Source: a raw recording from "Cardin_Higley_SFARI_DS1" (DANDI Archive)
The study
MeCP2 regulates gene expression; its loss causes Rett syndrome and its excess MECP2 duplication syndrome. The collection compares large-scale neocortical activity in control, MeCP2 knock-down and MeCP2 overexpression mice.

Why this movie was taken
It is one of many recordings, not chosen for its content. Male mouse 101, CRISPR MeCP2 knock-down, awake and head-fixed on a wheel; no stimulus listed. Dorsal neocortex, both hemispheres from above; GCaMP (470 nm excitation) brightens with pooled neural activity, each pixel pooling many cells. Left: fluorescence, fixed contrast. Right: dF/F against each pixel's clip mean, black -2.9%, white +4.7%, so mid-grey is near the mean. The authors corrected for blood flow, but changes along the midline and rear veins are likely residual blood signal; mottling is noise. 200 frames, 0 to 59.7 s, 0.3 s apart, each averaging 3 raw 10 Hz frames; every 4th image line used and enlarged, right panel smoothed. No motion or bleaching correction was added. Scale not recorded; view may be rotated or mirrored. Wheel speed (2 s means) is 0 until 18 s, 23 cm/s at 18-20 s, then varies from 1 to 22; face movement is 8-22 before 18 s and 15-30 after (0-100 scale).

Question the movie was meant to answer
How does cortical fluorescence vary over space and time, and does it change with running or face movement?

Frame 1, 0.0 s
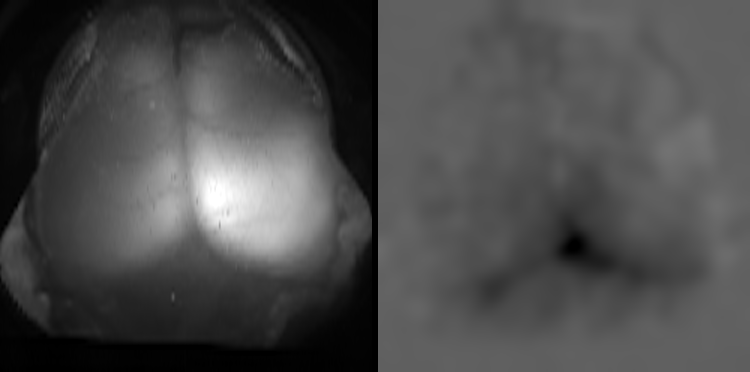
The dorsal neocortex of this awake mouse is a sheet of linked motor, somatosensory, visual and association areas, with the hemispheres joined through the corpus callosum. When its neurons fire, calcium enters through voltage-gated channels and synaptic receptors and binds GCaMP, which brightens; each pixel pools many cell bodies and their processes. In other mice, running and facial movement come with arousal, when acetylcholine, noradrenaline and thalamic input raise activity across much of the cortex. MeCP2 shapes neuronal gene expression, so its knock-down could alter these state changes, although one animal without a control cannot show that.

The mouse is standing still on the wheel, and its cortex is quiet: most of both hemispheres sits at or slightly below its clip mean, with only a faintly raised lateral patch in one hemisphere. That hemisphere's rear half is far brighter in raw fluorescence but not in dF/F, so the asymmetry probably reflects GCaMP expression or optics rather than firing. The deepest dip lies where the midline meets the rear edge of the cortex and extends along both rear margins, matching the junction of the sagittal and transverse venous sinuses. Residual absorption by blood explains it better than neuronal silence.

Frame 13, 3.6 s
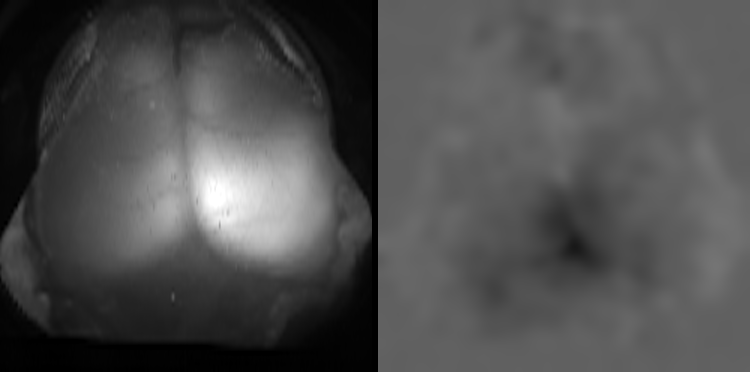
The resting cortex is not steadily quiet: its activity rises and falls together across both hemispheres within about a second, although the mouse is not running. Both hemispheres dip below their means at 0.6 s, recover by 1.2 s, and brighten by 1.8 s over central areas on both sides of the midline, more strongly in the hemisphere with brighter raw fluorescence. By 2.4 s that rise has collapsed, and most areas have settled near or just below their means at 3.6 s.

Probably, shared thalamic and neuromodulatory input, together with callosal links, makes neurons in many areas fire in step; small face movements could contribute, but cannot be matched at this timing. The venous junction stays low even while the cortex rises at 1.8 s, which supports a separate blood signal there. The low patch now reaching forward beside the rear midline could be quieter retrosplenial cortex or residual absorption by blood.

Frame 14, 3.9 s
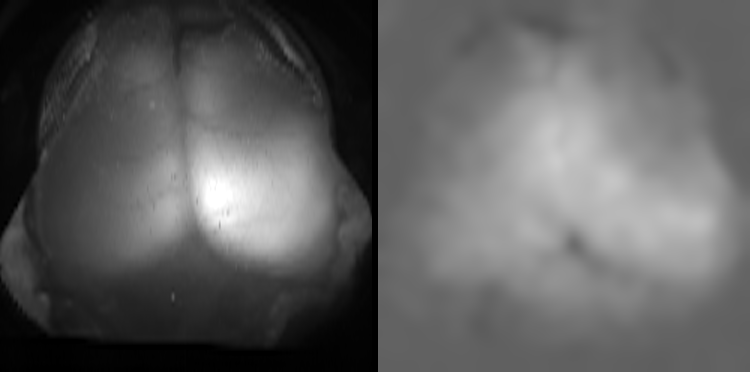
The cortex swings from quiet to broadly active within a single 0.3 s step, with the mouse still not running. Neurons in both hemispheres take part: dF/F climbs from near or below the mean to roughly 2-3% above it, most strongly in central areas flanking the midline and in the rear lateral cortex of the hemisphere with brighter raw fluorescence. Frontal and front-lateral areas rise less. The field outside the cortex stays at its mean, which argues against a lamp flicker.

So abrupt and bilateral a rise fits many neurons recruited almost together, probably by shared thalamic or neuromodulatory drive and callosal links; any spread between areas is too fast to resolve here. Blood-volume changes usually build over about a second, so they explain it poorly. The low patch beside the rear midline has lifted too, favouring quieter retrosplenial neurons over blood absorption. The venous junction brightens but stays below its surroundings, perhaps because light from active neighbouring cortex scatters into a persistent blood-related dip.

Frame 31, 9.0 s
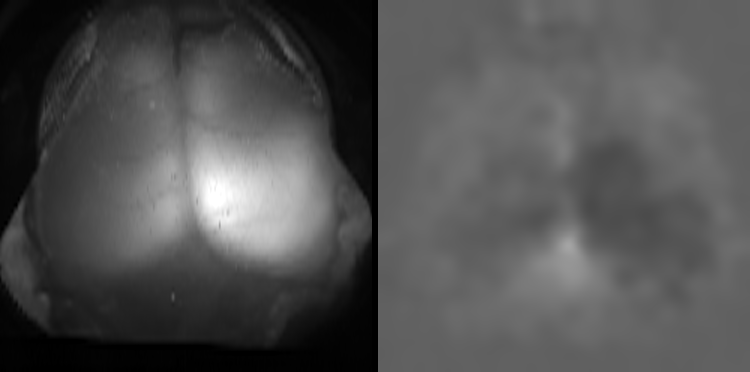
The widespread burst first moves backward, then dies away while the mouse stays off the run. From 3.9 to 4.2 s central cortex holds its rise, while medial and lateral rear areas climb to about 3.5% above their means in the hemisphere with brighter raw fluorescence and 2-3% in the other. Retrosplenial and visual neurons probably peak slightly later than those farther forward. By 4.8 s the central-front areas have lost most of their rise, while rear areas remain active; by 5.7 s most cortex is within 1% of its mean. Neurons probably stopped firing together, leaving calcium to be pumped out and GCaMP to dim. From 6.6 s the rear lateral cortex of the hemisphere with brighter raw fluorescence slips below its mean, partly recovers at 8.1 s, then dips more widely at 9.0 s, with a weaker dip in the other hemisphere.

The venous junction turns from dip to peak as the burst moves backward, extends along the midline and rear margins by 5.7 s, and still stands out at 9.0 s. Outlasting the burst along the sinuses fits a delayed blood response, though imperfect blood-flow correction makes its sign hard to interpret. My earlier "persistent" venous dip was therefore wrong: this signal reverses within a second.

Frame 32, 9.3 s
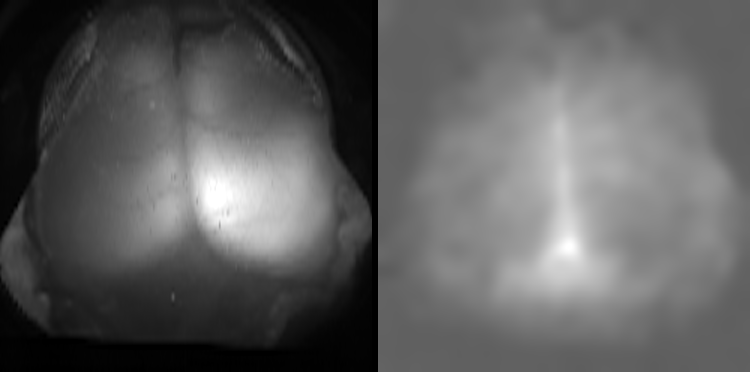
The cortex leaves its 9.0 s dip in one 0.3 s step, with the mouse still not running. Both hemispheres climb from at or below their means to roughly 1-2% above, including the rear lateral cortex that had dipped most, although part of that area stays lower than its surroundings. Neurons across many areas are probably recruited together again, but this rise is weaker and more even than the one at 3.9 s.

The venous junction brightens with the cortex, gaining about 2.6%, no more than central cortex of the strongly labelled hemisphere. Because it was already raised, it and a narrow band along the sagittal sinus become the brightest sites, close to the top of the range. The junction made a similar gain at 3.9 s from a much lower base, so light scattered from active cortex may be riding on a slower venous signal. A delayed blood response, as I proposed at 9.0 s, cannot alone explain so sudden a step. A venous pressure change or imperfect blood-flow correction could contribute, and may also inflate the cortical rise.

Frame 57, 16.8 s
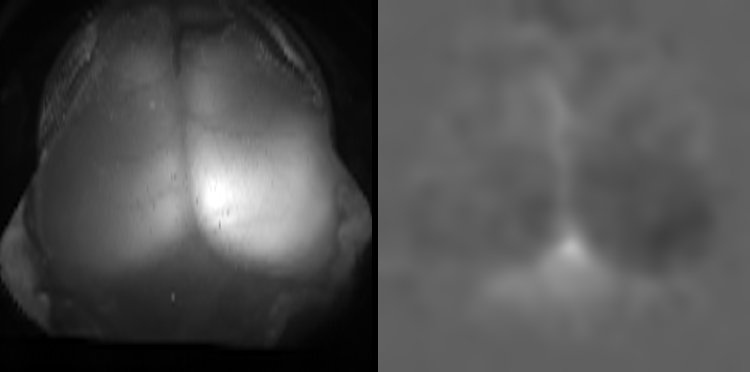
The resting cortex finishes one burst, fires another, and between them sinks at the rear. The 9.3 s rise grows for one more step, reaching 2-3% above the mean in rear areas of both hemispheres at 9.6 s, and is largely over by 10.5 s. A smaller bilateral rise of about 1-1.5% appears in a single step at 14.7 s and fades by 15.3 s, so shared drive still recruits neurons while the mouse stands still. Otherwise most areas hover near their means, but the rear half of the hemisphere with brighter raw fluorescence falls below its mean, patchily from 11.7 s, broadly by 15.6 s, and deepest laterally at 16.8 s. The other hemisphere shows only a weaker rear dip. Neurons in these rear areas, probably visual and neighbouring association cortex, may be firing less. The asymmetry could arise if sparser GCaMP dilutes the same change in the other hemisphere, though residual blood absorption remains possible.

The venous junction stays bright throughout, peaking with both rises and weakening by 16.8 s. Persisting this long through cortical quiet, it fits a slow shift in blood volume or oxygenation better than my earlier idea of a delayed response to the 3.9 s burst. The front midline darkens with each rise, at 9.9 and 14.4 s, then recovers, perhaps also vascular.

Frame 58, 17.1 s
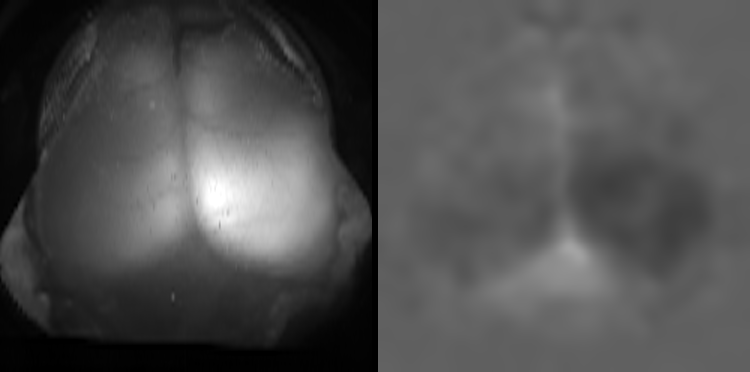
The rear cortex slips further into its low-activity state just before the run, which the wheel record places no earlier than 18 s. In the hemisphere with brighter raw fluorescence, the dip that was deepest laterally at 16.8 s now also takes in cortex beside the rear midline, reaching about 1% below its mean. A less depressed patch remains between the two low zones, so neighbouring areas, perhaps medial and lateral areas around visual cortex, are not quieting equally. Neurons there are probably receiving less shared drive, but the added drop is only about half a percent and could be an ordinary resting fluctuation.

The dip falls largely within the brightly fluorescent territory, and the other hemisphere dips only weakly, which still fits uneven GCaMP labelling. Frontal cortex stays near its mean, so this is not a cortex-wide shutdown. The venous junction's peak fades slightly while its surroundings stay raised, consistent with slow blood-related change.

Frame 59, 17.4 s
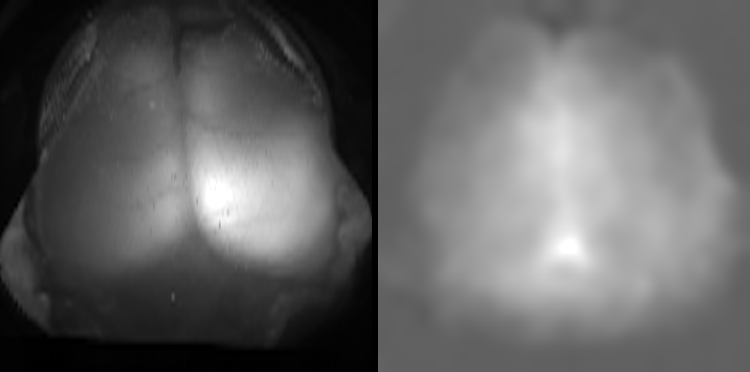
The cortex jumps from its low-activity state to a broad, bilateral rise in one 0.3 s step, while the wheel record still gives no running before 18 s. Neurons in both hemispheres are probably recruited together: most areas reach about 1.5-2.5% above their means, and the rear cortex that lay 1% below gains the most, about 3%, which erases its dip. In other mice, arousal and cortical activity often rise before locomotion, so this could be preparation for the run, but similar bursts at 3.9 and 9.3 s led to none.

Not all of this need be firing. The strongest signal follows the midline and saturates at the venous junction, and tissue behind the cortex brightens too. As at 9.3 s, a slight brain shift as the mouse tenses, a venous pressure change or scattered light could contribute. The slow blood change I favoured at 17.1 s cannot explain this step, although it may underlie the junction's sustained brightness.

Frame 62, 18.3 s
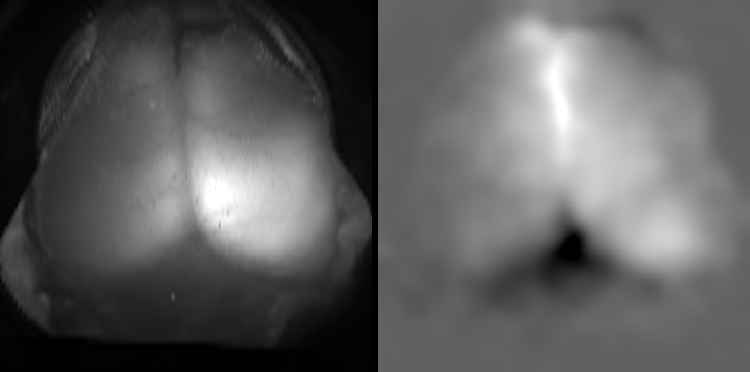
The cortex enters the run through a large burst of activity that starts before the recorded wheel speed rises. The 17.4 s rise grows by 17.7 s, saturating both sides of the midline and brightening the rear lateral cortex of the hemisphere with stronger raw fluorescence. It stays high at 18.0 s, then falls sharply by 18.3 s, though that hemisphere remains 2-3% above its mean. The wheel average for 16-18 s rounds to zero, so a first movement of up to about 1 cm could still accompany the rise. Still, 17.4 s now looks more like the first step of a run-related arousal response than another resting burst, probably as acetylcholine, noradrenaline and thalamic input recruit neurons. In other mice, cholinergic and noradrenergic axons across dorsal cortex brighten sharply when whisking starts, and whisker movement precedes walking (PMC10238096). The rear lateral area, perhaps visual, stays raised at 18.3 s.

The venous junction swings from saturated bright to black within 0.3 s, over 7%, while the front midline stays bright. Neither GCaMP decay nor slow blood-volume change readily explains that. Surface features shift by less than a fiftieth of an image line, far too little for a swing this size, so sideways brain movement is unlikely; a venous pressure change or movement in depth remains possible. Some of the midline burst may therefore be mechanical or vascular.

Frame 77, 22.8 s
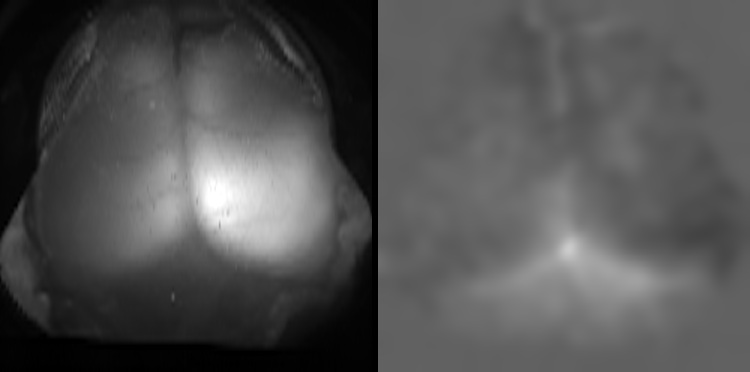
The rear cortex climbs again during the fast run, and cortical fluorescence then falls in steps as the burst decays and the mouse slows. At 18.9-19.2 s the rear half of the strongly labelled hemisphere, already nearly 3% above its mean, reaches about 3.5%, with roughly half that rise opposite. In other mice, locomotion raises visual cortical activity, so these may be visual-area neurons under run-related gain. By 19.8 s the rear rise has mostly gone, but frontal and central areas stay about 1% above their means. A second brief rise lifts both hemispheres to about 1-2.5% at 21.0 s. Only from 21.9 s, as wheel speed drops from about 22 to 8 cm/s, does most cortex return to its mean. The cortex thus shows a large transient on top of a smaller rise that lasts as long as the fast run.

The venous junction is bright at 18.9-19.2 s, dark from 19.5 to 22.2 s, and bright again by 22.8 s. The front midline stays bright until 22.5 s, then fades as the junction recovers. That largely opposed pattern strengthens the case for a venous pressure change, perhaps relaxing as posture or effort changes.

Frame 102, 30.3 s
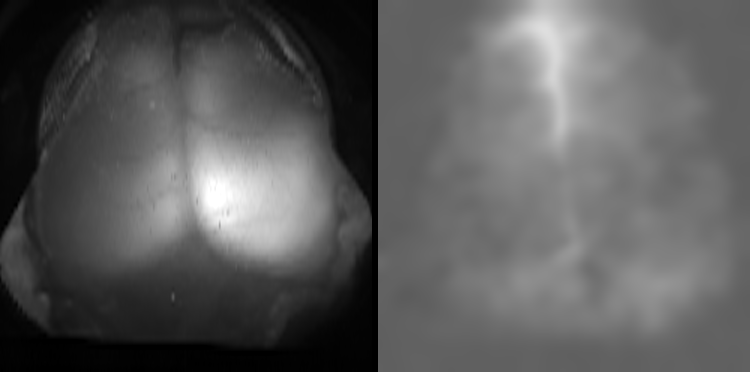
The cortex sinks to a low as the mouse nearly stops, then climbs in steps to a modest, widespread rise as it speeds up. At 24.0-24.6 s much of both hemispheres lies 0.5-1% below its mean, including the rear lateral cortex of the strongly labelled hemisphere, in a period when the wheel averages only 3 cm/s. Activity is near or just above the mean by 26.4 s, jumps to roughly 1% above at 27.0-27.3 s as the wheel average reaches 12 cm/s, and is similar at 28.5-29.1 s, when it reaches 17 cm/s. It falls back to the mean for a moment at 29.4 s and is about 0.5-1% up at 30.3 s. Run-related arousal could be recruiting neurons across areas, but tissue behind the cortex brightens too, so blood volume or imperfect correction may contribute.

The front midline swings further, from about 2% below its mean to nearly 4% above. Its forked front end and a side branch at 29.1 s resemble the sagittal sinus and its tributaries, favouring a vascular source. The opposed pattern I stressed at 22.8 s holds only in part: the junction is bright when the front is darkest, at 25.8 s, but both are dark at 24.0 s and both rise steeply at 27.0-27.3 s.

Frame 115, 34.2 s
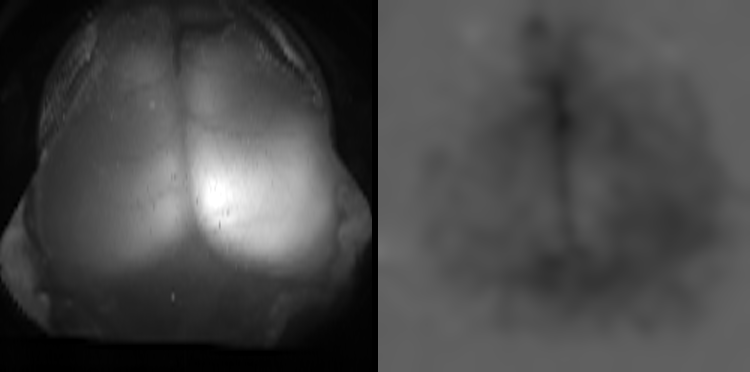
The cortex loses its modest rise in fast, bilateral swings rather than a smooth decline, and ends in a widespread low. From about 1% above its mean at 30.3 s it falls to the mean at 30.6 s and slightly below by 30.9 s, lowest in the rear lateral cortex of the strongly labelled hemisphere. It rebounds by 31.5 s, settles near its mean from 32.4 to 33.6 s, then drops to roughly 1% below by 34.2 s, with that rear lateral area among the lowest. The wheel average holds at 13 cm/s for most of this interval, so these swings are not explained by changing speed at that timescale. Shared drive to neurons in both hemispheres probably waxes and wanes within a run.

The front midline swings more, from nearly 4% above to about 2% below its mean. It opposes the venous junction at 33.6 s, but both are bright at 31.5 s and dark at 34.2 s, suggesting several vascular or mechanical influences. Tissue behind the cortex also dims at 34.2 s, so part of the final low may not be neuronal.

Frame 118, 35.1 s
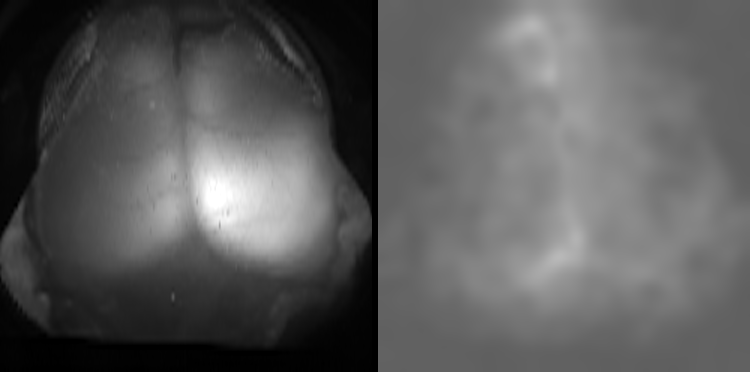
The cortex climbs out of its widespread low into a modest bilateral rise within about 0.6 s. The low first deepens slightly at 34.5 s in central and lateral areas of the strongly labelled hemisphere, while frontal areas hold steady at about half a percent or slightly more below their means. By 34.8 s most areas are at or just above their means, frontal and central ones together, and by 35.1 s they are about 1% above. The lateral part of that hemisphere recovers last and stays lower than cortex nearer the midline. Shared drive is probably recruiting neurons again across areas at once, with no resolvable front-to-back order.

The brightest sites at 35.1 s are the venous junction, with one transverse arm, and an arched structure at the front midline, all dark shortly before. Their in-phase reversal suggests a common change in venous pressure. Tissue behind the cortex brightens too, so the roughly 2% cortical gain probably overstates neuronal firing.

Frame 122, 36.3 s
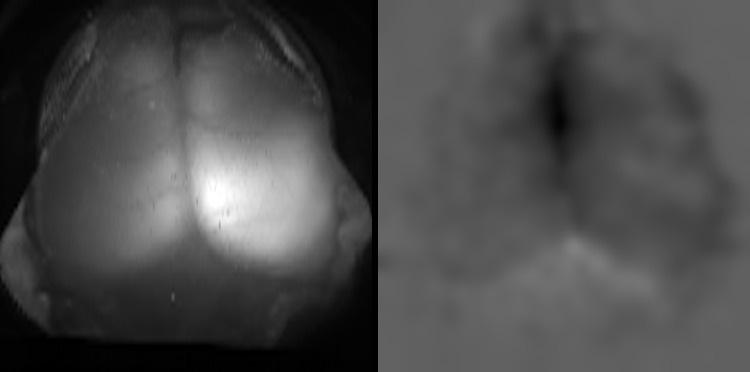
The cortex loses its brief rise within about 0.6 s and settles into a shallow bilateral low. Activity is already easing at 35.4 s, reaches or falls just below the mean by 35.7 s, recovers slightly at 36.0 s, then sits roughly 0.5-1% low at 36.3 s, slightly lower in much of the strongly labelled hemisphere. Shared drive to the neurons has probably waned again. Unlike at 34.2 s, tissue behind the cortex stays at or just above its mean, so this low is less easily blamed on a field-wide artefact.

The front midline changes far more, darkening as a narrow line at 35.7 s and reaching nearly 3% below its mean at 36.3 s, while the venous junction fades at 35.7 s, brightens to 2% above at 36.0 s and fades again. The in-phase reversal I stressed at 35.1 s therefore did not last. The bright transverse arm also switches sides as the strongly labelled hemisphere's lateral edge darkens. Surface features barely move, so unequal filling of the two venous arms is the likelier reason. It is not separable here from neuronal quieting near the midline.

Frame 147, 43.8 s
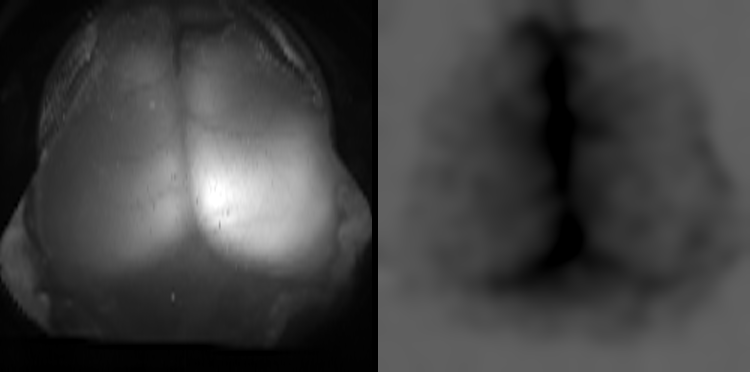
The cortex drops into its deepest low so far as the mouse nearly stops, then alternates between small rises and further lows. After a brief widespread rise at 36.9 s, rear areas still sit about half a percent above their means at 37.5 s. At 38.1 s both hemispheres fall by more than 1% in one step, and by 39.0-39.3 s most cortex is 1.5-2.5% low, with the midline and venous junction below -2.9%. The wheel averages 1 cm/s from 38 to 40 s, and face movement eases from 30 to 20, so withdrawal of run-related drive probably contributes. Cortex returns above its mean in one step at 39.9 s. A second low of about 1-1.5% follows at 41.1-42.3 s, a rear rise at 42.6 s, mainly beside the midline of the strongly labelled hemisphere, and a further low at 43.8 s.

The deepest lows weaken away from the sinuses and include tissue behind the cortex, so they are not simply neurons falling silent. In other running mice total haemoglobin falls early in the large draining veins (PMC11931294) and most dural vessels constrict (PMC4181491), so these sinuses may refill and absorb more light when running stops. A dark rear lateral patch at 38.7 s, in an area that has dipped repeatedly, may include real neuronal quieting. The front midline is low for most of the interval but rises about 1% above its mean at 39.9 s.

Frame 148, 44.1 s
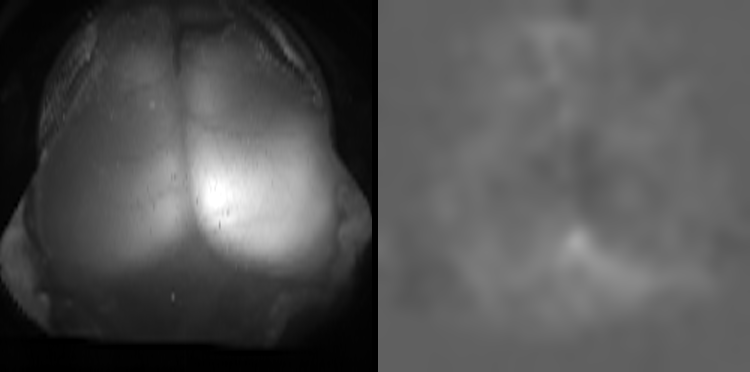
The cortex returns from its low to about its mean in one 0.3 s step, but much of this recovery looks vascular rather than a new burst of firing. Both hemispheres gain roughly 1-2% and end only slightly above their means, while the midline recovers from below -2.9% to near its mean and the venous junction rises by more than 4.5%, to about 2% above. Tissue behind the cortex recovers as well. Renewed shared drive to neurons may contribute, since wheel speed is rising at about this time, from a mean of 8 to 13 cm/s, but no cortical area stands out.

The rear margin of the strongly labelled hemisphere brightens much more than the opposite one. Raw fluorescence falls steeply there, but surface features shift by far less than the amount needed to produce this band, so unequal venous filling is the better explanation. The front midline recovers together with the junction, to slightly above its mean, so a common venous change fits this step.

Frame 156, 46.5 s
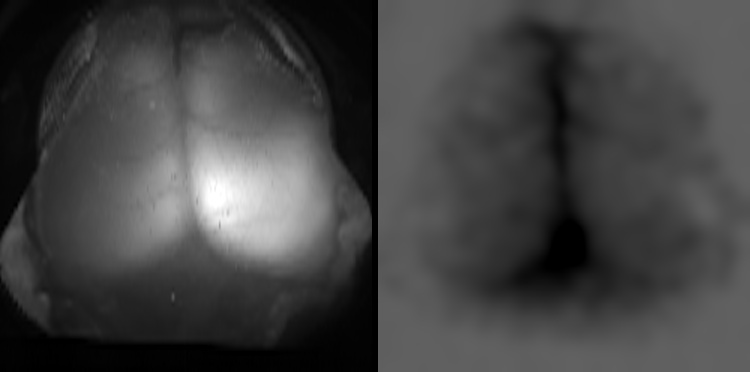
The cortex finishes a brief bilateral rise, then sinks into a low dominated by the venous sinuses as the mouse slows. At 44.4 s both hemispheres reach about 1% above their means while the venous junction stops standing out, so renewed shared drive to neurons probably contributed more than I allowed at 44.1 s. The wheel averages 13 cm/s from 44 to 46 s and 5 cm/s in the next two seconds. Most of the rise is gone by 45.0 s, and at 46.5 s much of the cortex lies about 1% low, with no sharply bounded area of quieting.

The sinus darkens in stages. The junction and rear margins drop by 45.3 s while the front midline stays near its mean; by 46.2 s the front midline has darkened as the junction partly recovers, and at 46.5 s both fall to or near the display floor. Tissue behind the cortex dims too. Venous filling or pressure could produce this as running weakens, and scattered light may deepen the cortical low, leaving any neuronal share uncertain.

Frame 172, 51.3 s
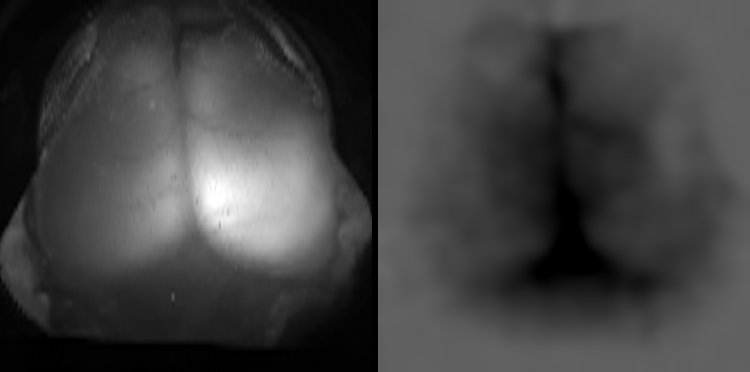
The cortex briefly recovers, then enters its longest low so far while the mouse hardly moves; the low looks only partly neuronal. The 46.5 s low lasts until 47.4 s. By 48.0 s both hemispheres and the venous junction are close to their means, with central-rear cortex beside the midline slightly above, perhaps as shared drive recruits neurons there. By 48.6 s the sinus is back at the display floor, and at 49.8-50.4 s the dark zone spreads along both rear margins while central cortex falls about 2% low. From 48 s the wheel averages only 1 cm/s and face movement falls to 15-16, its lowest since the run began, so run-related arousal has probably waned.

This low persists from 48.3 to 51.3 s. Its grading away from the sinuses fits increased blood volume absorbing light that correction misses. In other mice, running lowers haemoglobin in the large draining veins (PMC11931294), so refilling on stopping could have this sign. Neurons may also be less active, since cortex does not recover uniformly: a lateral patch in the strongly labelled hemisphere moves closer to its mean at 50.4 s, and frontal areas lighten by 51.3 s, while central areas stay low. That patch could reflect locally renewed firing, perhaps somatosensory, or uneven blood clearance.

